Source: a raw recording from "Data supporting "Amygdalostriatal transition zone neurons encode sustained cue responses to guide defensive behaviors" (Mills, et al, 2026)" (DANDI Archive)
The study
The authors image Drd1a- or Drd2-expressing neurons of the amygdalostriatal transition zone (ASt), between amygdala and tail of striatum, in freely moving mice during tone tasks or contextual fear conditioning. They ask how these neurons represent threat and reward cues and how this relates to defensive behaviour.

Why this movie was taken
It is one of many routine trials, not chosen for its content, and may be uneventful. Male Drd1a-Cre mouse K047 was trained on a reward tone and a shock tone. A one-photon head-mounted Miniscope records an unnamed calcium indicator, brighter when a neuron is active. Left: fluorescence, mostly out-of-focus glow. Right: local change from each pixel's baseline (30th percentile of this clip), smoothed, diffuse background removed; active cells are bright spots, paired light and dark edges residual motion. The clip runs 0 to 28.07 s, 140 frames about 0.2 s apart, each averaging 3 raw frames; motion-corrected, cropped, no scale. The reward tone starts at 8.9 s (nominally 10 s); the mouse is in the reward port 12.1 to 18.0 s. Body speed is highest at about 10 to 11 s. Reward delivery is not logged.

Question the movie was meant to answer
Does activity of Drd1a-expressing ASt neurons change around the reward tone and port visit, and if so in which cells, when and for how long?

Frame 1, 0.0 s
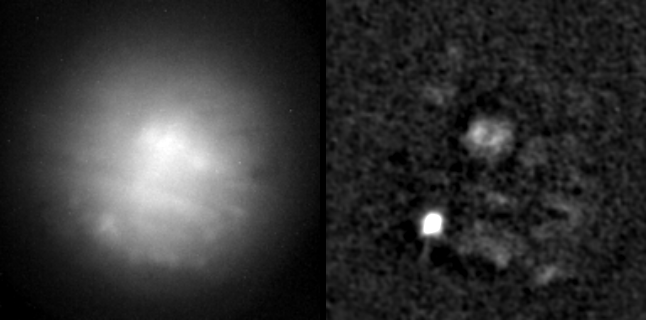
The Drd1a-expressing neurons of the ASt are probably mostly GABAergic, spiny projection-type cells, as elsewhere in striatum. Such cells rest at hyperpolarized potentials and fire when excitatory inputs converge; for ASt, other work describes inputs from auditory thalamus and cortex and from the amygdala. Dopamine acting on D1 receptors generally raises their excitability and supports plasticity, so a learned tone could come to drive selected cells. Firing opens voltage-gated calcium channels, and the indicator reports that calcium as a signal that outlasts the spikes. This trial asks whether the reward tone at 8.9 s and the port visit from 12.1 s recruit these neurons, or whether movement or ongoing activity explains any change.

Almost nine seconds before the tone, the population is mostly quiet but not silent. One neuron is strongly active: its compact soma stands far above its own baseline, and a faint thin process below it is probably a proximal dendrite. This transient cannot be a response to this tone. A broader, uneven patch lies over the brightest tissue and may be out-of-focus cells or neuropil, though early-clip bleaching could also raise it. Weaker patches elsewhere cannot yet be assigned to individual cells.

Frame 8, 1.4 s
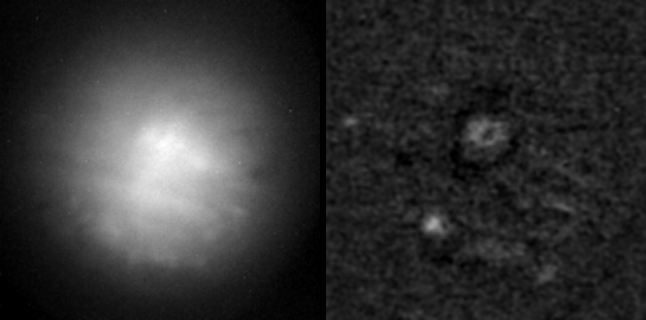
The strongly active neuron has probably stopped its burst, or slowed its firing sharply, and is now clearing calcium. Its soma dims steadily with no second rise, to about half by 0.6 s and a quarter by 1.4 s; the process beneath it is lost by about 0.4 s, as expected for a fainter signal dropping below background first. Pumps and exchangers in the plasma membrane and reuptake into the endoplasmic reticulum would lower calcium, while slow unbinding from the indicator stretches the decline, so firing may have ended before the clip began. This was a brief spontaneous event, seven seconds before the tone.

The patch over the brightest tissue and the weaker patches fade gradually together, which fits early bleaching or a shared neuropil decline better than separate cell transients. One dim patch above and to the side of it strengthens slightly near 0.6 s, then fades. At the side margin a small compact spot rises from 1.0 s to a peak near 1.2 s; it stands well above its own noise and the tissue hardly moves, so a second neuron probably fires weakly there.

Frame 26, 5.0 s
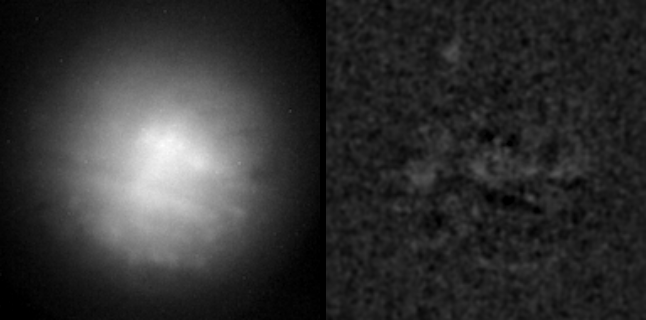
A second neuron, on the flank of the brightest tissue, fires briefly while the first finishes clearing its calcium. The new cell is absent at 1.4 s, clear at 2.0 s, weaker at 2.6 s and almost gone by 3.2 s. It fades in place without a matching dark edge, so a short burst of a few spikes is more likely than tissue movement; its elongated shape may include a proximal dendrite. The first soma is lost into background by about 2.6 s. Activity in these Drd1a-expressing cells thus looks sparse and not synchronous, perhaps because each needs its own convergence of excitatory input.

From 3.2 to 4.4 s no cell stands out, giving a quiet pre-tone reference. The central patch also disappears without rising again, still compatible with bleaching or a neuropil decline. At 5.0 s faint patches emerge beside it and near the field margin. The central light and dark bands suggest slight tissue displacement, so I would not yet call these neuronal activity.

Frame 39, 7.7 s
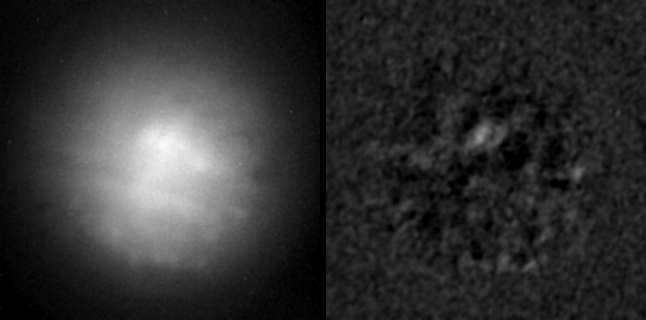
The tissue shifts under the lens at 5.3 s and again at 7.7 s, but between these shifts two neurons probably fire briefly. The patch in the brightest tissue swells at 5.5 s, fades by 6.5 s, and is flanked throughout by dark zones. At 7.7 s the pattern reverses: a light patch appears about where the dark zone lay at 7.3 s, with new light and dark edges across the tissue. Abrupt opposite shifts fit brain displacement better than many neurons switching on and off together. Body speed is close to zero here, so a head movement is likelier than locomotion.

The first candidate neuron is an isolated round spot near the upper margin, faint at 5.0 s, peaking at about 5.3 s and lost by 5.9 s. It has no dark partner, so a brief burst fits, although it starts with the first shift. The second is a compact soma-sized spot in the central tissue that rises at 6.1 s, peaks at 6.3 s and fades by 6.7 s. The tissue is then almost exactly at its reference position, which makes real firing more likely than displacement. All this precedes the tone, so either cell firing later will need more than timing to count as a cue response.

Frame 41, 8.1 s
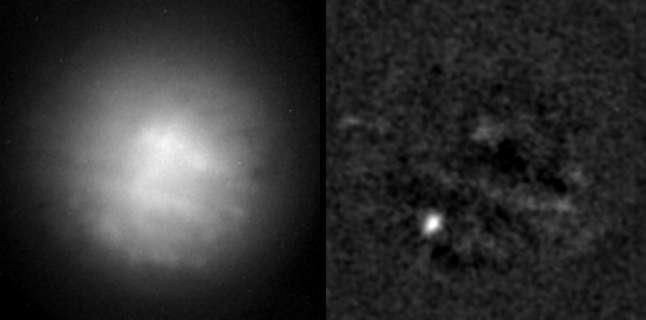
A neuron on the lower flank of the tissue has just started to fire, probably in a short burst, 0.8 s before the tone. Its soma is indistinguishable from background in the raw glow at 7.9 s and has begun to brighten by 8.1 s, where it is by far the strongest local change; smoothing over neighbouring frames makes that rise look more abrupt than it is. It lies exactly where the neuron active at 0.0 s lay, so this is probably the same cell bursting a second time. Spikes opening voltage-gated channels would let calcium in faster than pumps can remove it. The surrounding pattern also shifts slightly, and a weaker dark zone lies below the soma, but displacement alone would not make so compact and strong a spot with no equal dark partner. Body speed is near zero, so the cell is not driven by running; ongoing excitatory input or preparation for movement could be responsible, and this trial cannot say which.

The central patch fades while its dark neighbour persists and extends, and a diffuse light band forms beside it, still best read as tissue motion. Because this cell's calcium may still be decaying at 8.9 s, elevated signal then would not by itself be a tone response; a fresh rise would be needed.

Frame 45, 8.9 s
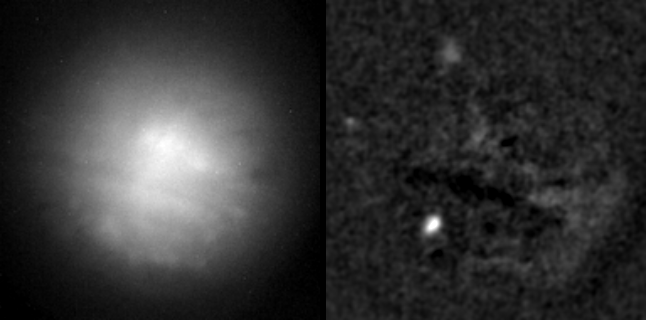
The lower-flank neuron reaches its calcium peak at about 8.3 s and is already well into its decline when the tone begins. Its soma is bright enough to show through the raw glow; it has lost about a quarter of its signal by 8.5 s and nearly two thirds by 8.9 s. A rise over about 0.4 s followed at once by decay suggests one short burst, after which extrusion and reuptake outpace entry. The dark zone beneath it deepens and then largely fades while the soma stays bright, which strengthens the case for real firing over displacement.

A small neuron at the side margin fires alongside it: its compact spot rises from 8.1 s, peaks near 8.5 s and fades, in the same place as the weak spot at 1.2 s. Both events precede the tone.

A third, weaker soma appears near the upper margin, where one fired at 5.3 s. Without temporal smoothing it is hardly above noise at 8.7 s and clear at 8.9 s, the frame in which the tone starts. It therefore rises at about tone onset, and this sampling cannot say which came first. The brain shifts abruptly in the same step, as it did at 5.3 s, so the cell may be driven by head movement, and having fired once without the tone it is weak evidence of a cue response. The central bands rearrange with that shift.

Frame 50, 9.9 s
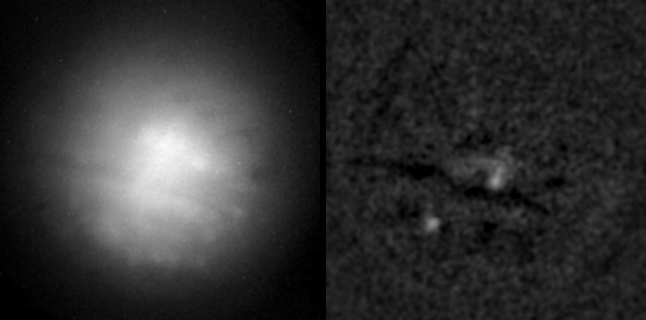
The tone's first second brings no clear, strong recruitment of these Drd1a-expressing neurons. The lower-flank neuron keeps clearing calcium, its soma dimming to a weak spot by 9.9 s, so the tone neither re-excites it nor visibly interrupts its decay. The upper-margin cell, which rose at about tone onset, fades from 9.1 s and is lost by about 9.3 to 9.5 s; its burst was weak and its link to the tone is undecided. Auditory input would typically arrive within tens of milliseconds, so strong direct drive should have raised calcium in other cells by 9.1 to 9.3 s, and none does.

A neuron in the central tissue probably fires at 9.9 s, about one second after tone onset, as the mouse speeds up. Its compact soma is near background in the raw glow at 9.7 s and clear one step later, with a fainter patch around it that may be processes or neuropil. It sits in the same place as the central spot that fired at 6.3 s without a tone, so the tone is not needed to drive it. The delay would suit action initiation or a slower cue-evoked process. It borders the persistent dark band, which shifts and narrows here, so displacement may add to its signal. The shared glow over the centre also starts to rise by 9.9 s, the first hint of a broader change.

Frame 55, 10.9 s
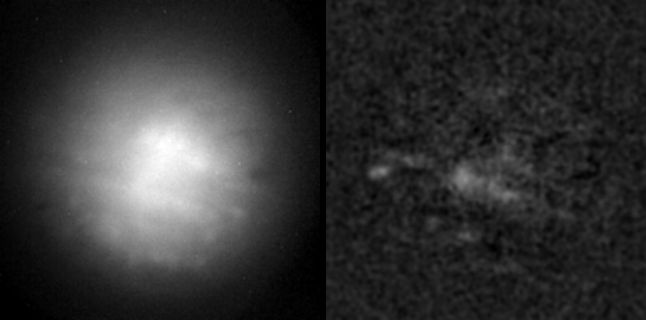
The population's shared glow rises as the mouse runs, by about 5% over the centre between 9.5 and 11 s, while only a few individual neurons stand out. The tissue returns close to its reference position over the same period, so lateral displacement does not explain the rise. Shared calcium in neuropil and out-of-focus cells, a focus change or an altered blood signal could each contribute. In the neighbouring ventral tail of striatum, some D1-expressing neurons respond at movement onset without any tone [PMC9897731], so locomotion is a reasonable driver.

The central neuron fired briefly: its compact spot is strongest at 9.9 to 10.1 s, then fades in place and is barely distinct by 10.7 s, as expected when clearance outpaces entry. Its onset about 1 s after the tone, as speed rises, suits action initiation as well as a slow cue response.

As it fades, a broader patch beside it strengthens from 10.1 s and persists, and may be blurred cells or neuropil sharing in the rise. On the side flank a small spot emerges by 10.3 s and holds to 10.9 s, probably another neuron firing over several frames. The dark bands fade as the brain settles, so motion may shape the central pattern.

The lower-flank neuron finishes clearing, nearly lost by 10.7 s, about two seconds after its peak. The tone has not re-excited it.

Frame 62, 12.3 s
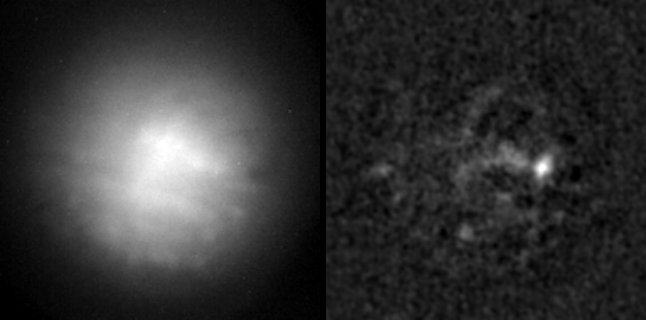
A Drd1a-expressing neuron on the side of the brightest tissue starts firing within about 0.2 s of port entry. Its soma is absent from the raw glow at 12.1 s and by far the strongest signal at 12.3 s; the faint trace seen at 12.1 s is only temporal smoothing. So steep and compact a rise, with only weak dark zones nearby, fits a burst of spikes loading the cell with calcium better than displacement. It begins over 3 s after tone onset, so port entry, approach, posture or expected reward are likelier drivers than tone onset. Reward delivery is unlogged, so a reward response cannot be identified.

The side-flank neuron behaves differently: it holds a steady plateau from 10.3 to 12.1 s, through the fastest running and the approach, and starts to decline at 12.3 s, just as the mouse enters. A plateau of nearly two seconds implies continued firing rather than one burst, so this cell spans the run to the port. The tissue hardly moves during the plateau, which argues against displacement. A weak lower spot, present from about 11.1 s, may be another such cell.

The central patch fades by 11.7 s, but displacement is small and the shared glow stays high to about 12.3 s, so a change in neuropil or blurred cells is at least as plausible as motion. A new band beside the active soma reappears with dark zones, again suggesting motion.

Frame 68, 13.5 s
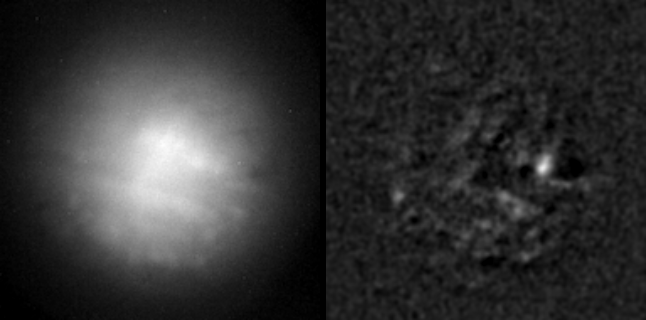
The port-entry neuron has probably ended its main burst within a few tenths of a second and is now clearing calcium while the mouse stays in the port. Its soma peaks near 12.5 s, then dims in place with no second rise, but still holds about half its peak at 13.5 s and remains the strongest signal. This decline is slower than that of the lower-flank neuron, which halved in about half a second, so a few late spikes may be prolonging it. The dark zone beside it deepens as the soma fades, so the two are not simply a displacement pair; that zone and the streak below it probably reflect residual tissue shift.

A second neuron probably fires below it just after entry: a spot emerges at 12.7 s, is strongest at 12.9 to 13.1 s and decays over about half a second, while the tissue position changes only slowly. The band beside the first soma fades. The side-flank neuron that was active during the approach is lost by about 12.9 s. A small spot on the opposite flank from the port-entry cell gradually strengthens and may be another cell. The shared glow begins to fall as the mouse stops running, so individual recruitment around the port visit remains sparse and the broad approach signal does not persist.

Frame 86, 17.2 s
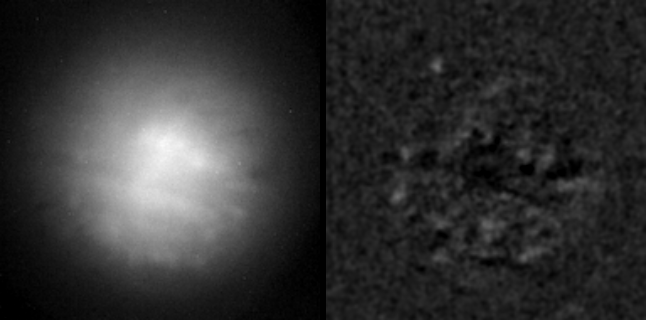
The port-entry neuron finishes clearing its calcium while the mouse remains in the port, so its activity marks the start of the visit rather than its full duration. Its soma is still distinct at 14.1 s, weak by 14.7 s and only a faint residue from 15.3 s, with no second rise. That fits one brief burst, perhaps with a few late spikes, followed by extrusion and reuptake. The shared glow also falls, reaching its pre-approach level by about 16 s, so the broad signal belongs to the approach and entry rather than to staying in the port.

Sustained brain displacement, possibly from the head posture held in the port, probably explains the dark zones that widen across the central tissue from 14.1 s and weaken by 17.2 s. The spot below the soma that peaked near 13 s is gone by about 14 s, as expected of a brief burst; the thin streak left nearby is better read as motion. The opposite-flank spot and a lower spot persist for seconds without a burst-like decay, leaving tonic firing or displacement possible. At 17.2 s a compact upper-margin spot is clearer away from these bands, perhaps a neuron firing weakly before port exit.

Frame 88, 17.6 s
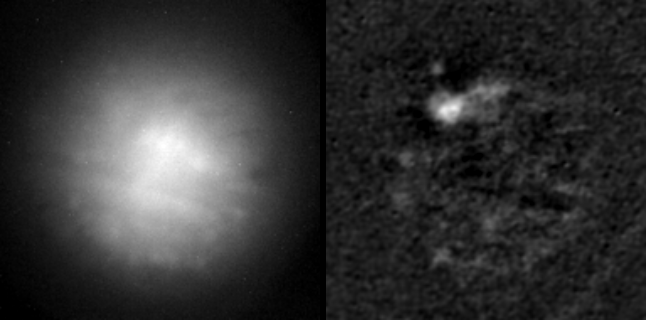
A Drd1a-expressing neuron at the upper edge of the brightest tissue begins to fire strongly about 0.4 s before the mouse leaves the port. Its soma is absent from the raw glow at 17.4 s and by far the strongest signal at 17.6 s, so it rises within one step; the diffuse trace at 17.4 s is temporal smoothing. A broad extension appears with it but is much weaker; it is wide for one dendrite, so blurred dendrites, neuropil or a co-active neighbour are all possible. The brain also shifts abruptly at 17.6 s, so the head is probably already moving, but the weak dark zones around the soma do not match its strength and displacement alone is unlikely. Preparation to withdraw, a posture change or something in the port could drive the cell; timing cannot separate these.

The small upper-margin spot does not build further, so any firing there was weak. The opposite-flank spot holds its level to 17.4 s while the displacement held during the visit has already largely relaxed, then drops with the abrupt shift. It therefore did not simply follow displacement, and weak tonic firing during the port visit stays possible.

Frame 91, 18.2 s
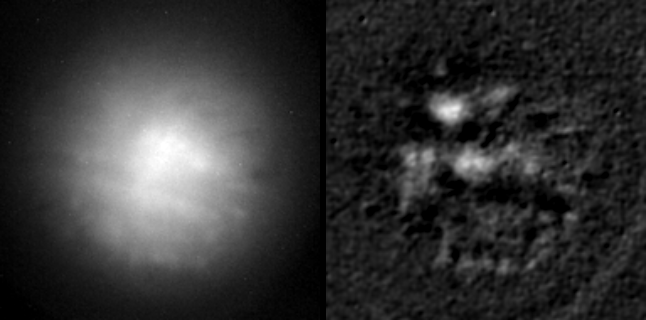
The upper-edge neuron reaches a calcium peak just before the mouse leaves the port and is already dimming as the mouse withdraws. Its soma is strongest at 17.8 s and has lost about two fifths of its signal by 18.2 s, so this burst probably lasted only a few tenths of a second and clearance now exceeds entry. The extension beside it peaks slightly earlier, at 17.6 s, and fades sooner. Thin dendrites can clear calcium faster than a soma because of their large surface relative to volume, but neuropil or a weaker neighbour would also fit.

Port exit at 18.0 s then probably shifts the brain under the lens. By 18.2 s, in one step, a broad central patch appears with deep dark bands above and below, while the extension sharpens beside a new dark edge. That looks more like displacement than synchronous firing, though a neuron within the patch remains possible. A pair of side-flank spots with a streak below builds from about 17.6 s, before this jump, so weak firing there is possible, but slower tissue drift is too.

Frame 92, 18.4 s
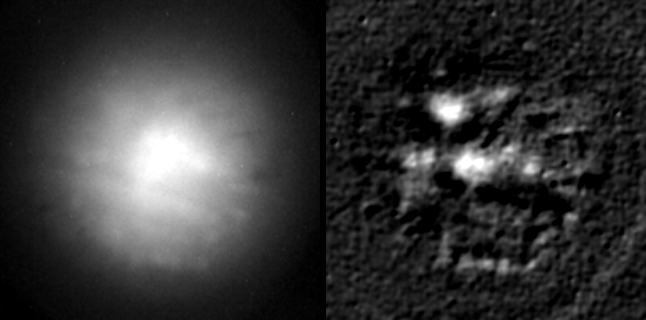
The tissue deep to the focal plane probably brightens as a whole just after port exit, because the raw glow over the centre rises clearly within one 0.2 s step. Shared calcium entry in out-of-focus Drd1a-expressing cells and their neuropil could do this, for instance if withdrawal from the port brings broad excitatory input. Axial brain movement could do it too, and the light patches and dark bands strengthening together in almost the same places favours a substantial motion or focus contribution.

Within the central patch, two compact lobes and a smaller spot beside them sharpen in place, so a few neurons may be firing there, but the deepening dark band below prevents a firm call. The upper-edge soma also brightens again, interrupting its decline; a few extra spikes are possible, though the shared brightening could lift it. The side-flank pair persists while the streak below it fades, so there is no sign of a fresh burst there.

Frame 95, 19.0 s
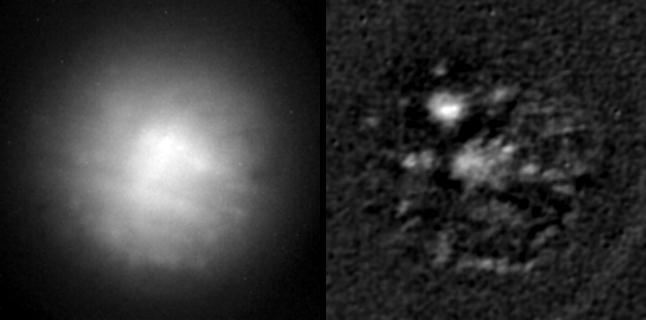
The upper-edge neuron probably fires a second burst just after port exit. Its contrast against its immediate surroundings nearly doubles between 18.2 and 18.6 s, slightly exceeding its peak before exit. The soma is still bright at 19.0 s, when most of the shared brightening has gone. The shared glow changed by only some 10%, too little to double the local signal, although a focus change during the displacement may have inflated it.

The tissue-wide brightening is short-lived. The raw glow stays high at 18.6 s and loses about half its excess by 19.0 s, a decline about as fast as that of the lower-flank soma before the tone, so its speed alone cannot exclude calcium. The brain, however, has not moved back sideways: it is still clearly displaced at 19.0 s. The fall in glow therefore needs another explanation, such as axial focus settling or a brief, shared neuropil signal that ends after withdrawal.

The central patch becomes diffuse over the same steps. One of its two lobes comes and goes erratically with the shift; the other declines gradually, so a neuron there remains possible. The smaller spots beside the patch fade in place, while the brighter of the side-flank pair holds its level.

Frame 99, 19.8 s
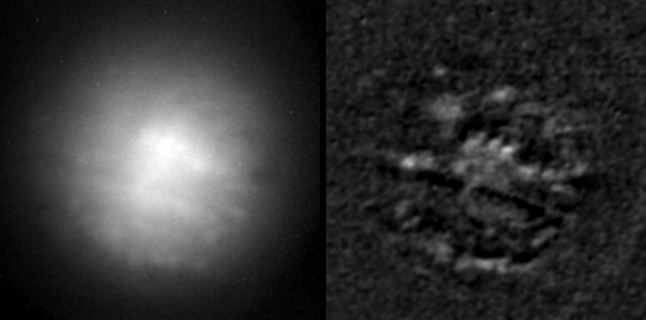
The upper-edge neuron has probably stopped firing and is clearing the calcium it gained around port exit. Its soma dims in place at every step from 19.0 s and is only a soft, faint patch by 19.8 s, about 1.2 s after its second, post-exit peak. That is close to the clearance rate of the lower-flank cell and faster than that of the port-entry cell. The compact core fades most, leaving a wider haze that could be proximal dendrites, neuropil or out-of-focus cells. Like the port-entry cell, this neuron is active only around a transition in behaviour.

The tissue stays in a displaced position as the central patch thins, its upper edge breaks into small lobes, and dark bands lengthen below it and beneath the side-flank pair. The brighter side-flank spot does not fade: its local signal holds or rises slightly to 19.8 s while the upper-edge cell declines beside it. Sustained weak firing is possible there, but its dark neighbours mean displacement cannot yet be excluded. No new burst is visible.

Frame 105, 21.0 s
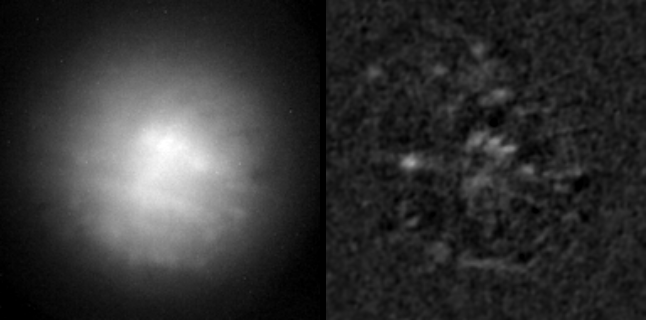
The upper-edge neuron finishes clearing its calcium within about two seconds of its post-exit peak: its soma is near background in the raw glow by 20.0 to 20.4 s, and the last soft patch merges with the surroundings by 21.0 s. The port-exit activity was therefore probably two short bursts, one just before and one just after withdrawal, with no lasting post-port firing in this cell.

The brain drifts back toward its baseline position, as the dark bands below the centre and along the lower tissue fade unevenly. The side-flank spot stays compact, is strongest near 20.4 s and remains distinct as its dark neighbour largely disappears, so a neuron with sustained low-rate firing after port exit is now more plausible than motion. The three central lobes are less clear: one strengthens at 20.4 to 20.6 s together with a small tissue shift and then weakens, and a dark gap still borders them.

At 21.0 s, two faint spots appear near the upper margin in one step, one with a haze beside it. These could be neurons starting to fire three seconds after port exit, or a small focus shift; only their next steps can tell.

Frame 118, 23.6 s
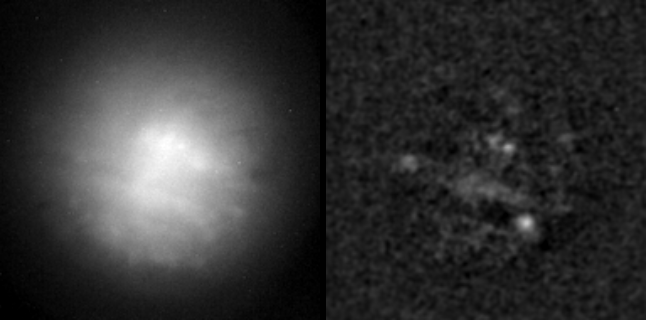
A Drd1a-expressing neuron low in the tissue, on the flank opposite the cell that fired before the tone, fires about 5.5 s after port exit, well after the tone and port visit. Its soma is absent from the raw glow at 23.4 s and is the strongest signal at 23.6 s, consistent with a burst loading calcium within 0.2 s. The shallow dark zones beside it do not match its strength, so displacement alone is unlikely. It lies many soma widths from the pre-tone neuron, far more than the tissue moves, so it is a different cell.

The two upper-margin spots were probably neurons firing briefly: both jump in the same step at 21.2 s and fade over about a second while the tissue position changes little. Shared input could explain their coincidence. The haze between them is lost by 21.8 s, which suits brief neuropil activity or a focus shift.

Two central lobes stay in place after the dark bands weaken, making neighbouring neurons more plausible. They strengthen to about 23.2 s and then weaken together with the broad patch below, as the shared glow also rises and falls, so neuropil input or focus change remains possible. The side-flank cell stays active with little tissue displacement, which supports sustained firing, then weakens by 23.6 s without a fresh burst.

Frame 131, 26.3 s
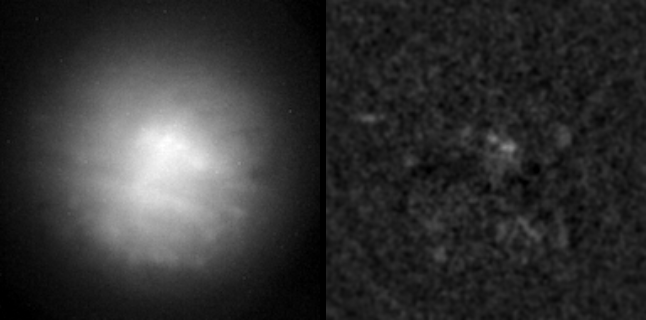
The late lower-flank neuron probably fires twice. After its first burst at 23.6 s its soma falls to about a quarter by 24.6 to 24.8 s, then more than doubles to a second, smaller peak at 25.0 to 25.2 s before clearing by about 26.5 s. The tissue moves by only a few hundredths of a soma width through the dip, no more than during the first burst, so displacement did not hide the cell and a second burst is the better reading.

Between its bursts an elongated spot nearby appears at 24.4 s, peaks at 24.6 s and is nearly gone by 25.0 s, probably a second neuron or a stretch of dendrite active for under a second. At the side margin the spot that fired at 1.2 and 8.5 s becomes active again at 24.4 to 25.0 s, and above the central lobes another cell probably fires weakly from 24.0 s. Several neurons thus take turns here with no tone or port visit.

The two central lobes stay in place while the broad patch below is lost by 25.0 s, which favours two neighbouring neurons with weak, persistent activity. In the haze beneath them, the central spot seen at 6.3 and 9.9 s brightens again at 25.4 to 25.8 s, so it too recurs without the tone. The side-flank cell is nearly lost by about 26.5 s.

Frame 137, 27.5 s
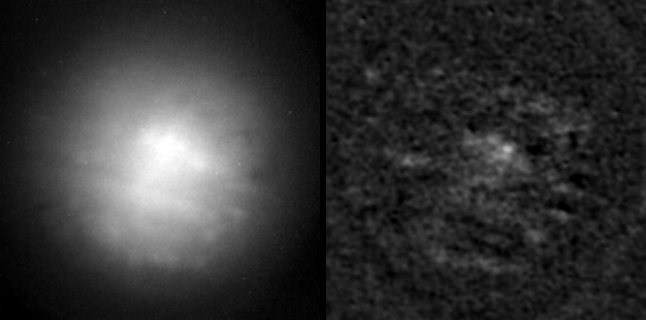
The mouse becomes more active near the end of the trial, and the brain probably shifts with it, so most of the new pattern reflects movement rather than firing. Body speed over the last 1.5 s is among the highest of the trial. From 26.7 s dark zones form beside the central pair of lobes, and by 27.3 to 27.5 s, when displacement peaks, paired light and dark streaks cross one flank and the lower tissue.

The two central lobes behave differently as this begins. Both hold in place to 26.7 s; the upper one then loses its round shape, while the lower one persists and brightens gradually to 27.5 s inside a widening haze. A slow rise over about 0.6 s could be a few added spikes with neuropil activity, but the deepening dark spot beside it makes displacement at least as likely. This weakens the case for two independently active neurons, without excluding it.

A weak, round lower spot fades by about 27.1 s. An elongated spot strengthens at the site of the side-flank neuron that was active after port exit, so that cell may be resuming weak firing as movement picks up. No neuron fires a clear burst like those around port entry and exit.

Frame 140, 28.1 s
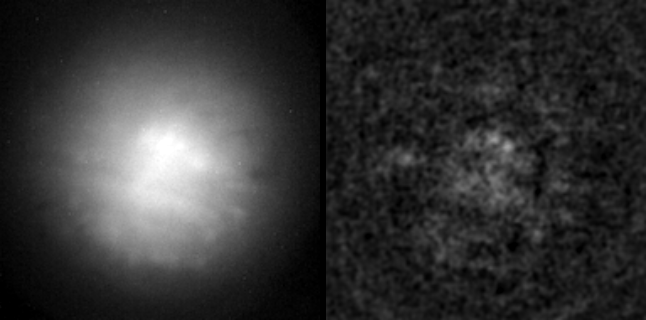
The Drd1a-expressing population ends the trial without a new strong single-cell burst, but with a broad rise in shared glow while the mouse moves quickly. The tissue settles from its last displacement, and the paired flank streaks and the dark spot beside the central lobes weaken by 27.9 s. As they do, the upper lobe becomes round and distinct again beside the lower one, which dims slightly. This restores some support for two neighbouring, weakly active neurons.

The haze beneath them spreads through the central tissue from 27.7 s. It persists after sideways displacement has returned almost to zero, so shared neuropil input or blurred deeper cells become more plausible; a focus change is still possible, since a dark line forms along its flank at 28.1 s. The side-flank spot persists and becomes rounder, so that neuron is plausibly firing weakly again.

Across this trial, the tone recruited no clear, strong response. The shared glow rose during the run to the port and fell in it, one neuron stayed active through the approach, and others fired briefly near port entry and exit. Similar bursts before the tone and after the visit mean one trial cannot establish cue or reward tuning.

